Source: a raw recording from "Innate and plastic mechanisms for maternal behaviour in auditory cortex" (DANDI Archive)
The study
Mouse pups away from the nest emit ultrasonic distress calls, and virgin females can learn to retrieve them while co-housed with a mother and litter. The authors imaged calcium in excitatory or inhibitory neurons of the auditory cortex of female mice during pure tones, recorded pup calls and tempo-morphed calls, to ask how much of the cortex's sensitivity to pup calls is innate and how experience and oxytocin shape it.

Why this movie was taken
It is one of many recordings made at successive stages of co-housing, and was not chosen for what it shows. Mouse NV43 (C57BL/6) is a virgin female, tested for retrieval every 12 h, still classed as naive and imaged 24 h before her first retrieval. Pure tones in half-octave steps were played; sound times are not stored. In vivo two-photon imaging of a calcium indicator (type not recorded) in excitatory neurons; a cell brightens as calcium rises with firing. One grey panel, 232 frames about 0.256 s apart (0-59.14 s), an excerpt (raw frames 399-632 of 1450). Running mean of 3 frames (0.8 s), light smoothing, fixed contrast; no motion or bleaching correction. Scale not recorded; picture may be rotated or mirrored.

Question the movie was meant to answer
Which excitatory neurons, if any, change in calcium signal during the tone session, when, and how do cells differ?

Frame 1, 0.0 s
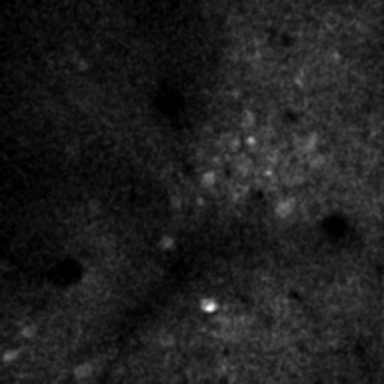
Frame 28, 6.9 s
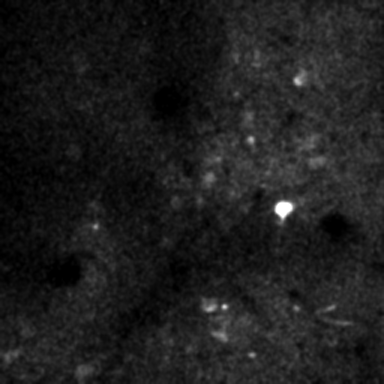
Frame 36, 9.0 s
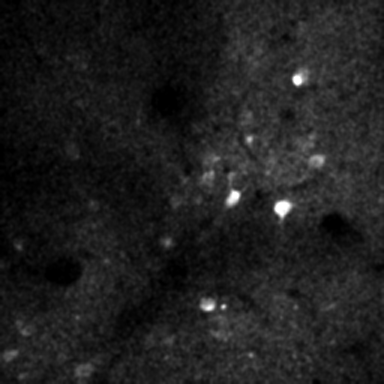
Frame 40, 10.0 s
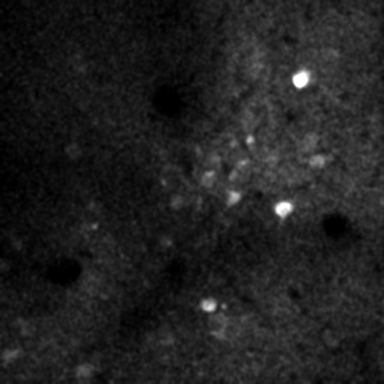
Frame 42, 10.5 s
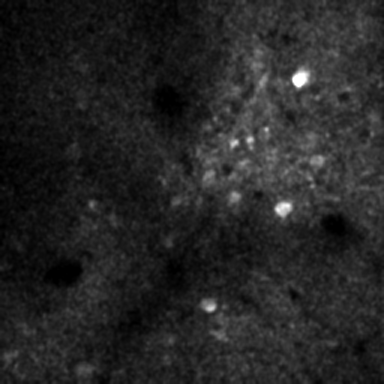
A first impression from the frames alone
The response sequence appears to repeat after about 46 s, as if nine tones play in a fixed order. Seen: the dark-band neuropil rises near 0.3 and 5.4 s and the cluster neuropil peaks near 10.5 s. The same band, band, cluster order returns at about 46.3, 51.5 and 56.6 s, so all three are shifted by about 46.0-46.1 s. Somata shift by the same amount: vessel-side onsets go from 0.8 and 5.6 s to 46.6 and 51.7 s, and the small far cell's peak from 11.0 to 57.1 s. Arithmetic: 46.1 s is nine steps of about 5.12 s (20 frames each, about 180 per cycle). Half-octave steps over four octaves would need exactly nine tones, and 1450 raw frames would hold about eight such cycles. Inference: the stimulus order is fixed, so hidden tone identity could be recovered from the imaging. My notes saw the 5 s spacing but not this longer repeat. The excerpt holds only about 1.3 cycles, and the first event sits at its very start.

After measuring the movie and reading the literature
Hidden tone schedule repeats every nine slots
Although no sound times were stored, brain images from one mouse show responses every 5.1 seconds whose pattern starts over about every 46 seconds, in the same order on two recording occasions.

Auditory cortex neurons brighten shortly after a tone they prefer, so an unlabelled movie can still carry the imprint of its stimulus schedule. The first reader proposed a loop of nine tones. No stimulus log or silent recording is available and the full recordings could not be folded, so sound as the driver is inferred. The repeat itself is seen.

In the main movie the tissue responds on a 20-frame (5.12 s) beat, and the spatial pattern of its rises matches best at 180 frames (46.1 s), about four times better than at other long lags. Cluster neuropil in the last 13 s tracks the first 13 s at r=0.95, the small far cell at 0.95 and the vessel-side soma at 0.91. Of 60 automatically chosen spots, 22 repeat beyond their own null, where 3 would be expected; 38 do not. The upper-right soma fires strongly on the first pass and hardly on the second. Motion is small, and sub-second averaging cannot produce a 46 s repeat.

A 1.3-cycle excerpt is weak evidence alone. Of five tone movies, four show the repeat individually; NV50 does not reach significance (p=0.12). The one movie with pup calls shows none. Onsets fall at raw-frame phase 0-2 modulo 20 in five of five tone movies, so they are timed from the start of acquisition.

The strongest test used NV43's second session, where the same vessels are recognisable. Among 180 possible offsets the match between sessions peaks at exactly zero (p=0.0006). The similarity structure of the nine slots agrees too (r=0.75). This survives removing the two strongest slots; removing three leaves zero only fifth, although the similarity structure still agrees (r=0.62, p=0.005). The excerpts come from different loops, which speaks against a fresh shuffle each cycle and against one long frozen list.

Several measurements are weaker. Whole-block tests within single movies are mostly not significant, and only 3-4 of 11 slots find the right partner. Pairs from different mice mostly do not align, but one peaks one frame from zero, so a list shared by all mice is undecided. Nine distinct tones are not shown, and frequencies are not assigned.

The record gives no order and the source paper could not be opened; its Methods may state it. The nearest work opened reconstructs tone sequences from human fMRI. This is a property of the experiment, not new biology. Its use is practical: stimulus-locked reanalysis of recordings without a log, with the caution (inference) that a fixed order ties each tone to the one before it.

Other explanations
1. Order reshuffled each block: predicts no consistent lag and no alignment between sessions. Contradicted; 0.04.
2. Intrinsic slow rhythm or arousal: should not align to raw-frame count across sessions. Contradicted in NV43; 0.01.
3. Motion or scanner artefact: residual motion at lag 180 correlates -0.28 to 0.38 with no consistent sign; the repeat is spatially patterned and cell-specific. 0.02. A non-sound event locked to acquisition cannot be excluded from pixels alone, but has no nine-slot pattern to offer.
4. Processing: the 3- or 5-frame running mean and smoothing act over at most 1.3 s and cannot make a 46 s repeat; excerpting does not splice. Excerpting does leave few pairs at long lags, so their correlations are noisier. The shuffle tests keep that pair count, and the cross-session test does not depend on long lags.
5. One long frozen list without a loop: would not align at equal frames modulo 180. Contradicted in NV43; 0.02.
6. Fewer than nine distinct tones, or a silent slot: not excluded; 0.2.
7. Simple ascending order: neighbouring slots are unlike (main lag-1 r=-0.15); disfavoured, not excluded.
8. Same list in all mice: undecided. Matrices between mice give r -0.12 to 0.34. Of 14 different-recording pairs not from one mouse, none peaks exactly at 0, but NV25 with the second NV43 session peaks at 179, and main with NV50 ranks 0 third, so this is not a perfectly clean negative control.

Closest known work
Nearest: PMC5694557 (opened at passages): tone sequences reconstructed from fMRI in human auditory cortex. Same: recovering which tone played from cortical imaging. Differs: human BOLD, tuning models trained on known tones. Left as new: recovering slot timing and loop length, without a log, from public mouse calcium movies; frequencies are not recovered here.
PMC7331716 (opened at passages): two-photon imaging of mouse A1 with 3-48 kHz half-octave tones, 4-6 s gaps, five repeats. Same: half-octave tones at a similar gap. Differs: known stimuli, four sound levels, no schedule recovery.
PMC8387235 (opened at passages): co-housed virgin females; auditory cortex located with pure tones in pseudo-random sequence at 0.5-1 Hz. Differs: electrophysiology, faster tones.
PMC5578681 (abstract only): inferring stimulus features from neural responses without advance knowledge. Differs: model-based, not schedule recovery from calcium movies.

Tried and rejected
Whole-block (20-frame) correlation as a within-movie test: one usable pair per movie, p=0.04-0.64 in tone movies. Cross-mouse slot similarity as proof of one list for all mice: no clear match; NV50 with the second NV43 session p=0.04 does not survive ten comparisons. Other cycle lengths in the cross-session match: 60, 120, 240 and 300 rise somewhat (up to 0.057 against 0.098 for 180), 180 is highest. Searches for a published account of this schedule found none.

